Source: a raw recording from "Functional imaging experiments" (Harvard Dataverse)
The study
27 tethered flies, each with one mushroom body output neuron type labelled (MBON03, MBON04 or MBON22), were imaged by two-photon microscopy in five 5-minute trials. Flies were single-housed, group-housed, or single-housed and never given a second fly (housing inferred from file labels). The collection was made to compare activity across social experience and trials.

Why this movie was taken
It is epoch 1 of 5, the control trial, for a single-housed adult female Drosophila never given a second fly, 10 min after mounting, head-fixed on an air-supported ball. There is no timed stimulus and walking is not shown. Neurites of MBON22 (MBON-calyx) express GCaMP6s and tdTomato. Three panels show one field: top, GCaMP6s (green, calcium); middle, GCaMP6s dF/F, black (0 or less) through purple and orange to pale yellow (1 or more), with F0 each pixel's 20th percentile in this movie; bottom, tdTomato (magenta, calcium-insensitive). Single plane, 0.386 µm/pixel, orientation unknown; 300 frames, 1.00 s apart, each the mean of 8 raw frames, aligned on tdTomato and smoothed. Focal drift, deformation and bleaching are uncorrected, so changes shared with tdTomato may not be calcium. The authors excluded the first minute because scan onset appeared to affect fluorescence.

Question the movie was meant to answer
Does GCaMP6s signal in MBON22 neurites change over five minutes in a fly that is alone, when and where, and does tdTomato change with it?

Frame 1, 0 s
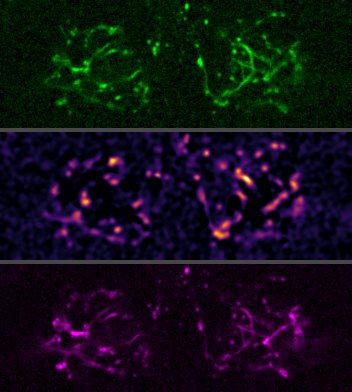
MBON22 (MBON-calyx) is a mushroom body output neuron whose dendrites, in other work, lie in the main calyx, posterior pedunculus and ventral lateral horn, while its axon ends in the crepine on both sides of the brain (PMC4273437). In the calyx olfactory projection neurons deliver odour input to Kenyon cell claws, so MBON22 can sample activity at the mushroom body's input stage. The two branched, varicose arbors here, centred about 68 µm apart, could be the left and right calyces or the paired crepine terminals; one plane of unknown orientation cannot say. GCaMP6s reports calcium entering through synaptic receptors and voltage-gated channels, smoothed over about a second; tdTomato marks the same neurites regardless of calcium. With no second fly and no timed stimulus, the trial probes ongoing activity and its slow drift.

At the start, both arbors hold measurable GCaMP6s signal, and dF/F is raised in scattered segments on both sides, most strongly at the bend of a long neurite near the midline and along a branch of that arbor. Neighbouring segments sit at or below baseline, a mosaic that could mean local calcium but equally a slightly different focal plane. Scan onset and later bleaching could also raise this first reading, so I would not yet call it activity.

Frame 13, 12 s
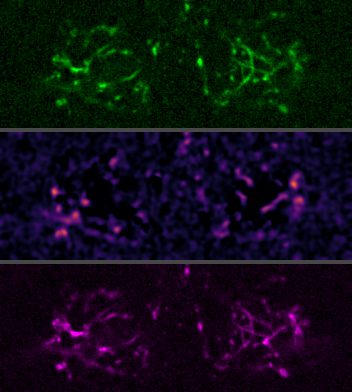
MBON22's central neurites lose GCaMP6s signal in both arbors during the first 9-11 s, while the outer edges keep or gain it, so this is not one arbor-wide change. dF/F at the midline bend and upper branch falls steeply within 2 s. By 9-11 s the web of the neighbouring arbor and the midline varicosity have each lost about a quarter of their GCaMP6s. tdTomato in the web barely changes and at the bend is as strong as at the start, so the fall is not simply membrane leaving the plane. Less calcium in these neurites is possible, but the light of scan onset, acting on the indicator or on the fly, fits so early a change at least as well.

Both outer edges behave differently: after a dip at 2-3 s their GCaMP6s rises against steady tdTomato, which bleaching alone would not produce.

Between 11 and 12 s the tissue itself shifts. tdTomato weakens along the bend and oblique branch while the opposite arbor's inner branches come further into view, and GCaMP6s follows in both. Those inner branches are still dim in tdTomato, so their reading below baseline probably reflects a different plane more than low calcium.

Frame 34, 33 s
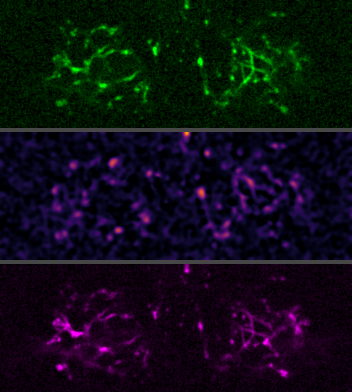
MBON22's central neurites regain GCaMP6s, and then the tissue begins to move to another depth. Between 12 and 20 s the neighbouring arbor's web recovers about a fifth of its GCaMP6s with no change in tdTomato, and dF/F returns at the midline bend and upper branch. Bleaching does not reverse, so the early fall was a passing dip; whether the cells' calcium or their response to the scanning light recovered cannot be told. Both outer edges peak together near 17 s, about a tenth above their 12 s level relative to tdTomato, which could be calcium shared by the two sides.

Between 30 and 33 s the mosaic breaks up in both arbors at once. Hot segments at the bend and along the oblique branch to the outer edge fade, while central branches rise from below baseline. tdTomato falls by about 15% along the bend and oblique branch and rises by about a fifth in the opposite arbor's inner branches, mostly between 30 and 31 s, so neurites are leaving and entering the plane. A small step in depth, perhaps from the fly moving, explains this better than synaptic drive. The topmost midline punctum also changes shape in both channels.

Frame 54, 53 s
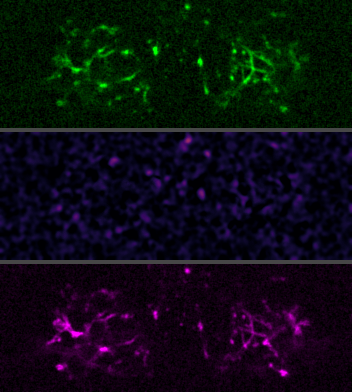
MBON22's outer neurites lose GCaMP6s on both sides, while the inner pattern fades mainly because the tissue drifts in depth. At 36 s dF/F is still raised along many branches. By 44 s GCaMP6s has fallen at both outer edges, both rebound together for a second or two at 46 s, and both are low again by 53 s. tdTomato at the edges stays steady throughout. A fall and rebound shared by the two sides suggests changing calcium, perhaps from varying synaptic drive, and steady bleaching cannot explain it.

The bend, upper branch and oblique branch are different. Their tdTomato sinks with their GCaMP6s, while the opposite arbor's inner branches gain tdTomato, so these neurites are leaving and entering the plane. The neighbouring web changes little.

Movement also affects the midline: the topmost punctum repeatedly shifts and splits in both channels, so its brief dF/F peaks at 42-46 s and near 52 s are probably displacement. The midline varicosity dims in tdTomato too, so its falling dF/F is weak evidence for calcium.

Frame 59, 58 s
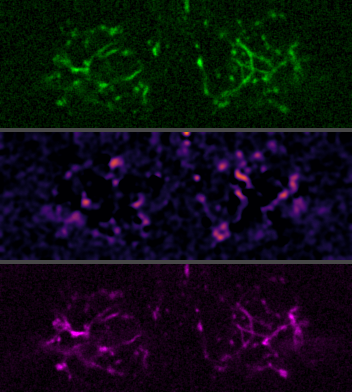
The tissue around MBON22 probably shifts back toward the depth it occupied before the step near 30 s; this is not a calcium transient. A partial shift comes first at 56 s, when dF/F rises faintly and tdTomato strengthens along the bend and oblique branch. Between 57 and 58 s the old mosaic returns within a second: dF/F climbs at the midline bend, the upper branch and the oblique branch to the outer edge, while many central branches on both sides drop below baseline.

tdTomato reorganises with it. The oblique branch becomes continuous, the opposite arbor's inner branches fade, and the large punctum between that arbor and the midline loses about 40% of its tdTomato. Synaptic drive could raise calcium in some neurites, but it would not bring membrane into view in the calcium-insensitive channel. The topmost punctum is displaced in both channels as well, perhaps as the fly moves.

At the outer edges the two channels shift together, so GCaMP6s relative to tdTomato hardly changes. Displacement of this size therefore does not imitate the earlier fall there, which leaves calcium the likelier cause of that fall.

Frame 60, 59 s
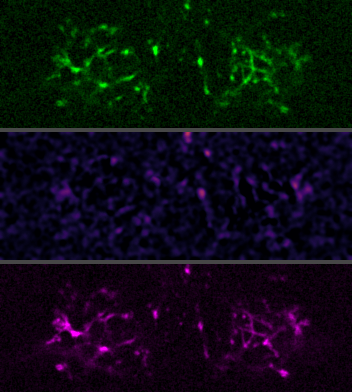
The brain tissue carrying MBON22's neurites slips back within a second, so the 58 s shift was a brief excursion, not the lasting return to the earlier depth I proposed. dF/F collapses along the upper branch, the oblique branch and the midline bend, while central branches in both arbors recover from below baseline to near it.

GCaMP6s could dim this fast as calcium is cleared, but clearance would leave tdTomato unchanged. Instead, tdTomato loses the continuous oblique branch, the central web fills in again, and the puncta beside the midline brighten. A muscle-driven jolt, such as a leg or proboscis movement, could displace the brain this briefly, though behaviour is not shown.

The midline varicosity and the outer edge beyond the oblique branch stay modestly raised. Some calcium there is possible, but tdTomato at that edge changes shape too, so I see no clear MBON22 response.

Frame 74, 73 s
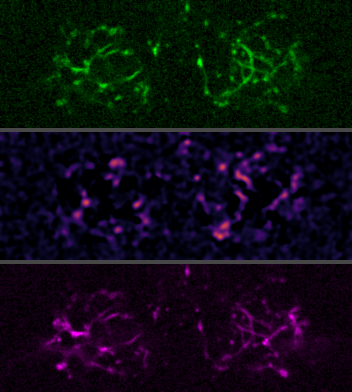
MBON22's neurites move back toward the alternative depth, first partly and then more fully, so the jolt at 58 s now looks like one of several recurring excursions rather than an isolated event. Both arbors are quiet at 61 s. At 64-66 s a weak version of the mosaic appears along the upper branch and midline bend, fades by 68 s, and returns strongly between 72 and 73 s while many central branches drop below baseline. At 73 s tdTomato reveals the bend and fills the oblique branch to the outer edge, while the large inner punctum near the midline dims. Body movement or muscles pulling on the brain probably displaces the tissue, though neither is shown.

Between the two excursions, around 70 s, GCaMP6s rises by about a tenth at the outer edges of both arbors while their tdTomato stays steady and the mosaic is absent. A small calcium rise shared by the two sides is the simplest reading, and scan onset cannot explain a change this late.

The midline varicosity is brightest at 66 s and weaker at 73 s, but its tdTomato also dims, so its change is weak evidence for calcium.

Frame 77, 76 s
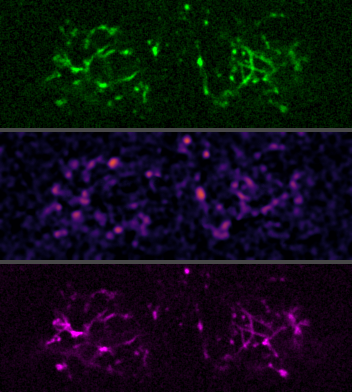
The tissue holding MBON22 slips back from the alternative depth, mostly within a second, so the 73 s state was another brief excursion. By 74 s dF/F falls at the midline bend, along the upper branch and along the oblique branch, and tdTomato drops in the bend and oblique branch with it. The dark central regions of both arbors recover more gradually, reaching near baseline by 76 s.

After that return, GCaMP6s climbs from 74 to 76 s in both arbors. The outer edges rise on both sides while their tdTomato changes only slightly, so more calcium there is plausible, as at 70 s. The midline varicosity also rises with little tdTomato change, although it varied with focus before and is a weaker witness. The neighbouring web gains tdTomato along with GCaMP6s, so part of its rise is refocusing, and dF/F also lifts between the neurites, so part is not in MBON22 at all. The topmost punctum shifts toward the field edge at 74-75 s and back by 76 s, so the brain has not fully settled.

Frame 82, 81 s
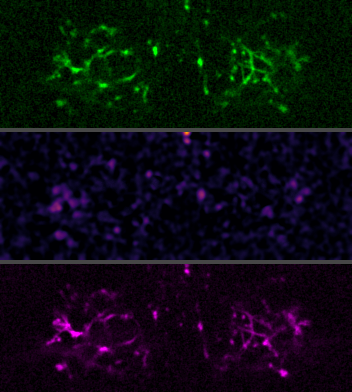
MBON22's outer neurites build a small rise together in both arbors, the clearest shared signal so far. From 76 s GCaMP6s increases along both outer edges, peaks at 79 s about a tenth higher relative to tdTomato, and has begun to fall by 81 s. tdTomato at the edges stays steady, and the earlier excursions moved both channels together there, so calcium entry is the better explanation. A rise and fall over several seconds suits a burst of activity reported through GCaMP6s. Input reaching both sides, or a neuron whose axon serves both, would synchronise them.

The inner neurites do not follow. The midline varicosity and the neighbouring arbor's central web hold a modest, flickering elevation until 80 s and then drop toward baseline within one second. That drop coincides with displacement: the topmost punctum splits at the field edge in both channels. tdTomato in the web and varicosity changes little, so some fall in calcium there is also possible.

The field between the neurites darkens at 77-78 s, opposite to the edges, so a general change in background does not create their rise.

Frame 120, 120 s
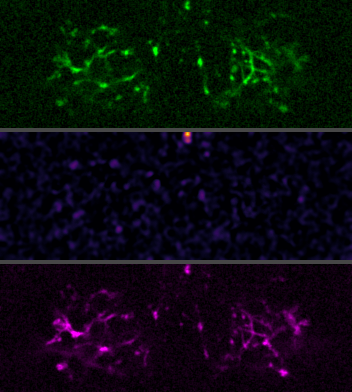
MBON22's outer neurites fall to their lowest level so far, together in both arbors. The decline that began at 80-81 s continues, and after a partial pause GCaMP6s sinks by 93-94 s to about a third below its 81 s level relative to tdTomato. By 100 s both sides have recovered most of the way and then stay fairly low to 120 s. tdTomato at the edges changes little, and recovery rules out bleaching, so a bilateral fall in calcium is likely, perhaps as ongoing drive to the neuron lapses.

The inner neurites are steadier. The midline varicosity and neighbouring web are modestly raised at 87 s and 101-103 s and near baseline by 107 s, without the deep trough at 93-94 s. The two sets of neurites therefore do not simply share one signal.

The brain sits steadier than before, but not still: near 108 s a faint version of the mosaic appears for about a second. The topmost punctum also shifts in both channels while its dF/F flickers, so I would not call that calcium.

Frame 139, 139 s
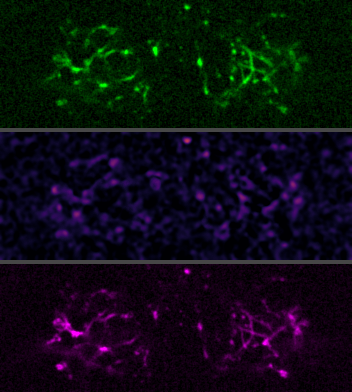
MBON22's inner neurites dip together and recover, then the outer neurites rise, before the tissue moves again. At 131-134 s GCaMP6s falls by roughly a tenth in the neighbouring web and the opposite arbor's inner branches while their tdTomato stays similar, and it is back by 136 s. A loss shared by both sides with membrane still in view suggests lower calcium, although the inner neurites have proved sensitive to depth.

At 137 s GCaMP6s relative to tdTomato climbs by a few percent to a tenth at both outer edges, again on the two sides together. Shared drive to MBON22 could do this, and tdTomato there changes little.

Between 138 and 139 s a new excursion begins. tdTomato along the oblique branch strengthens by about a third, and dF/F rises along it, so the oblique segment's gain is membrane entering the plane. The topmost punctum, elongated or split at the field edge through 133 s, is compact and farther inside by 136 s in both channels. The edges' last gains therefore mix calcium with displacement.

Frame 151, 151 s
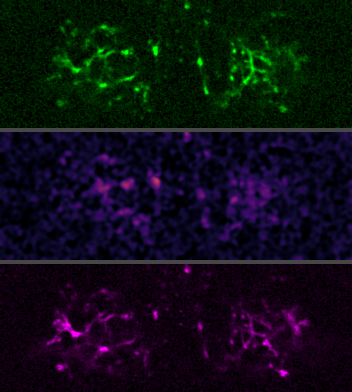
MBON22's inner neurites gain GCaMP6s in both arbors while its outer neurites lose it, so the two sets now move in opposite directions. The depth excursion begun at 139 s comes first: it peaks at 140 s, when tdTomato fills the oblique branch and the dark-and-bright mosaic returns, and has reversed by 143 s.

From 147 to 151 s GCaMP6s rises in the neighbouring arbor's web by about 15% with little tdTomato change, and along the opposite arbor's inner branches by more, though there tdTomato rises too. dF/F is strongest in the large punctum between that arbor and the midline. Calcium shared by the inner neurites is plausible, perhaps from a common input, although no odour delivery or behaviour is shown. Part of the 151 s brightening is field-wide, because dF/F also lifts between the neurites.

Both outer edges sink to a low near 149-150 s, about 13% below their midpoint relative to tdTomato, and rebound together at 151 s with tdTomato flat. A general change in brightness could not lower the edges while the web climbs.

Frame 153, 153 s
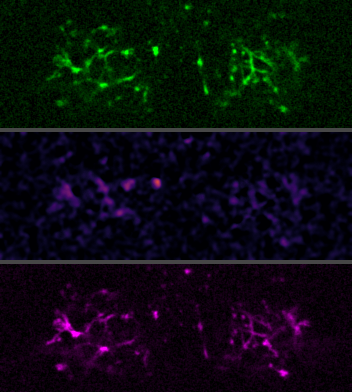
MBON22's outer neurites rise in both arbors as the inner rise collapses. Between 151 and 153 s GCaMP6s relative to tdTomato climbs by about 10% at the opposite outer edge and 15% at the neighbouring one, and tdTomato there does not change to match. Signal between the neurites falls across the field over the same two seconds, so the edges brighten against the trend. Calcium entering the outer neurites on both sides is therefore more likely than refocusing.

The broad central rise does not last. dF/F in the opposite arbor's inner branches drops by 152 s and only partly returns at 153 s, while the neighbouring web and midline varicosity fade more steadily. GCaMP6s could dim over 1-2 s as calcium is cleared, but the field-wide fall shows that part of the 151 s rise was not MBON22 calcium.

The brain also moves: tdTomato shows more of the oblique branch at 152 s and less again at 153 s. The large punctum between the opposite arbor and the midline stays high, but it nearly saturates the display and is a poor gauge of small changes.

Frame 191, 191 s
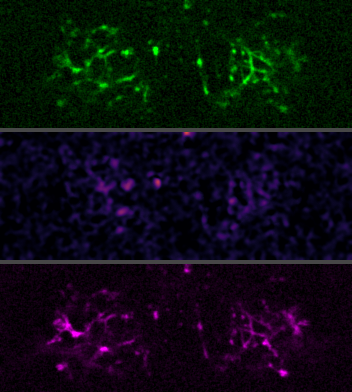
MBON22's outer neurites rise and fall several times, in step across the two arbors. GCaMP6s at both outer edges is high at 154-160 s, low at 166 s, raised again near 172 s, low at 175 s, high from 178 s, and still raised at 185-187 s before dropping sharply at 191 s. tdTomato at both edges stays nearly constant, so these swings, of roughly 20% between high and low, probably report calcium. Drive reaching both sides, or activity in axons that project to both, could keep them together.

The inner neurites follow a different course. The neighbouring web rises at 163-166 s as the edges fall, and rises slightly again at 188-192 s, while the opposite arbor's inner branches slowly gain tdTomato as well as GCaMP6s. Depth drift therefore explains much of the inner gain. Depth does not explain the edges, where earlier displacements moved both channels together.

At 191 s the topmost punctum stretches toward the field edge in both channels, so its high dF/F there is probably displacement. The large inner punctum's dip at 166 s is shared by tdTomato and is no sign of a local calcium change.

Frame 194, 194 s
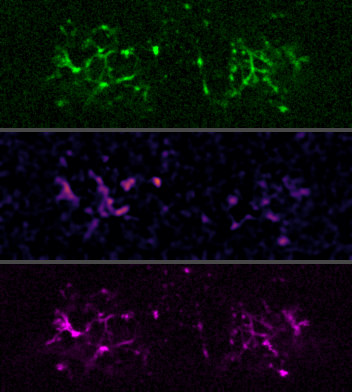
MBON22's outer neurites gain GCaMP6s in both arbors over three seconds, most simply because calcium rises on the two sides together. Relative to tdTomato, the signal climbs by nearly 30% at each outer edge between 191 and 194 s, with a rise at every second between. The neighbouring arbor's lowest outer punctum brightens too. tdTomato at the edges stays flat, and the field between neurites darkens over the same seconds, so neither refocusing nor a general change in brightness accounts for it.

The opposite arbor's inner branches also brighten, but their tdTomato rises by about as much as their GCaMP6s. Those neurites are mainly coming into the plane, and their gain should not be read as added calcium. In the neighbouring arbor the web peaks at 192 s and then fades as tdTomato in the web and midline varicosity weakens, which is the same movement seen from the other side.

The topmost punctum moves inward in both channels, so the brain has shifted. Displacement and a shared outer calcium rise thus occur together, possibly because the fly moves, though behaviour is not shown.

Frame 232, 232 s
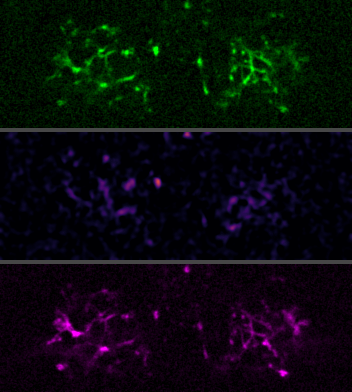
MBON22's outer neurites lose GCaMP6s slowly in both arbors, reach a trough together at 224-225 s, and partly recover by 229-232 s. Relative to tdTomato the loss is about a quarter from 200 s to the trough, while edge tdTomato stays strong. The decline over some twenty seconds could be calcium settling after the rise at 194 s as drive to the neuron fades. The shared recovery shows that bleaching is not the main cause.

The opposite arbor's inner branches look raised for about half a minute, but tdTomato accounts for most of it. It dips with GCaMP6s at 200 s, is strong from about 205 to 222 s, and weakens by 226-232 s, so these neurites are mainly held in better focus. A modest calcium contribution remains possible, because GCaMP6s at 226 s outlasts the tdTomato.

The neighbouring web is near its usual GCaMP6s level, with tdTomato somewhat lower. It does not share the edges' trough, so inner and outer neurites again behave separately. The topmost punctum still shifts at the field edge, so motion persists.

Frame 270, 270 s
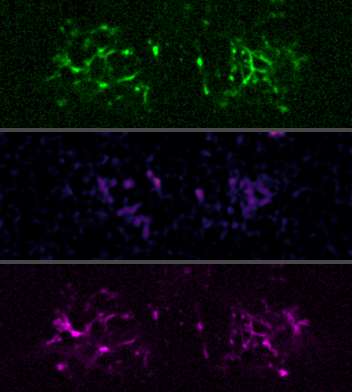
MBON22's inner neurites pass back and forth between two depths, more than once, rather than giving a calcium transient shared by both arbors. Around 255-257 s and again at 264-266 s the opposite arbor's inner branches and isolated spots along the neighbouring inner margin brighten, while the web between goes dark and its tdTomato thins. At 253, 261-262 and 270 s the balance swings the other way. Synaptic drive could be patchy, but it would not remove membrane from view.

By 270 s the spots and inner branches have fallen back, while the web and midline varicosity rise. tdTomato strengthens in the varicosity and its neurite, the topmost punctum almost disappears, and another structure enters at the field edge, so this is a larger movement.

The outer edges change on their own timetable and together on both sides. GCaMP6s relative to tdTomato is slightly raised near 250 s, falls by about 15% at 257 s, recovers by 260 s and is intermediate by 270 s. tdTomato stays strong there, so modest shared calcium changes are likely, and a steady loss from bleaching is not.

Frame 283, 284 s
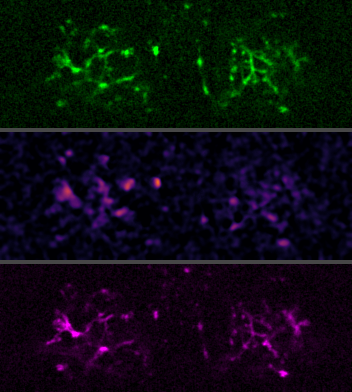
MBON22's outer neurites gain GCaMP6s in both arbors, gradually from about 280 s and steeply to 284 s. Relative to tdTomato the rise over the interval is about a quarter at the opposite edge and a sixth at the neighbouring one, and it includes the neighbouring lowest outer punctum. It begins before the general brightening described below, and edge tdTomato increases only slightly, so calcium entering both sides together is the likeliest cause. Shared synaptic drive could produce it, and bleaching plainly has not removed the indicator's response.

The opposite arbor's inner branches strengthen too, unevenly, through 279-281 s. tdTomato there also rises, so much of that gain is refocusing. The neighbouring web, as the tissue moves, fades after 270 s and recovers only weakly.

Between 282 and 284 s signal rises between the neurites across the field in both channels, so part of the final jump in dF/F is not MBON22 calcium. The midline varicosity dims, its neurite thins in tdTomato, and the topmost punctum returns, all signs of displacement. The edge rise survives when the background is discounted.

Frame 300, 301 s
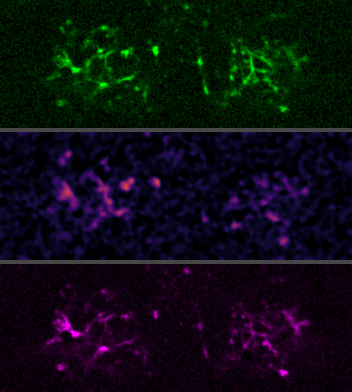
MBON22's outer neurites keep a raised GCaMP6s level on both sides to the end of the trial. Both edges drop at 285 s as the tissue is displaced, recover by 287 s, ease at 295 s, and are strong again at 298-301 s, at about a fifth above their midpoint relative to tdTomato. The neighbouring arbor's edge and lowest outer punctum share this plateau. tdTomato there stays similar, so sustained calcium in both sides' outer neurites is likely.

The opposite arbor's inner branches are also raised, with a dip near 285-287 s that tdTomato shares and that therefore reflects depth. The neighbouring web holds a modest elevation although its tdTomato is weaker. A slow gain of GCaMP6s over tdTomato in the inner neurites of both arbors could be calcium, or tdTomato bleaching faster.

Over five minutes the inner pattern was shaped mostly by depth changes. The outer neurites instead rose and fell over seconds to tens of seconds in near lockstep across the two arbors. Their high level this late argues against bleaching, and their steady tdTomato against displacement, as the main cause.

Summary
MBON22's dendrites, in other work, lie in the calyx, pedunculus and lateral horn, and its axon ends in the crepine on both sides (PMC4273437). Which of these the two arbors are is not settled. My notes often credited synaptic drive, but no input was imaged; projection neurons, Kenyon cell output in the calyx and modulatory input are all possible sources.

Over five minutes MBON22's neurites behaved as two sets, each matched across the midline. The outer edges and outer puncta of both arbors rose and fell together: high near 17, 79, 154-160, 178-187, 194-200 and 284-301 s, low near 53, 93-94, 150, 191 and 225 s, with a range of roughly 0.73 to 1.25 times their midpoint relative to tdTomato. The inner neurites were dominated by depth. They drifted throughout and made brief excursions, clearest at 58, 73 and 140 s, each reversing within seconds. They also dipped together, with tdTomato still in view in the web, at 9-11 and 131-134 s.

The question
Yes: GCaMP6s changes, and where matters. At the outer edges it changes while tdTomato stays nearly flat, with left-right correlation near 0.9 at no delay after slow trends are removed, against at most 0.25 when one side is shifted in time. The 58 s displacement barely altered the edges' ratio of GCaMP6s to tdTomato. Calcium is therefore the likeliest cause; recovery and late high levels argue against bleaching. The same pairing appears in this fly's four later trials (0.93-0.98). At the bend, oblique branch and opposite inner branches tdTomato changes with GCaMP6s, including 194-222 s, so those changes are mostly depth. The first minute may also carry scan onset effects. One fly's control trial cannot show any effect of isolation.

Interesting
1. Outer and inner neurites carry nearly independent signals (correlation about 0.1-0.2), although each is matched across the midline. They may be separate compartments of MBON22 or two labelled cell types. I am confident of the separation, not of its cause. Single-cell labelling with volumetric imaging would decide it.

2. The inner neurites have about three times more GCaMP6s relative to tdTomato than the outer ones. That could mean higher resting calcium, unequal reporter levels or different cells. Lifetime calcium imaging, or a calcium-insensitive GFP in place of GCaMP6s, would separate these.

3. The two sides move together within the one-second sampling. An axon serving both sides, or common input, would explain it. Silencing one MBON22, or imaging faster, would test which. Synchronised behaviour video would show whether the shared rises and the brain's brief displacements follow the fly's movements.

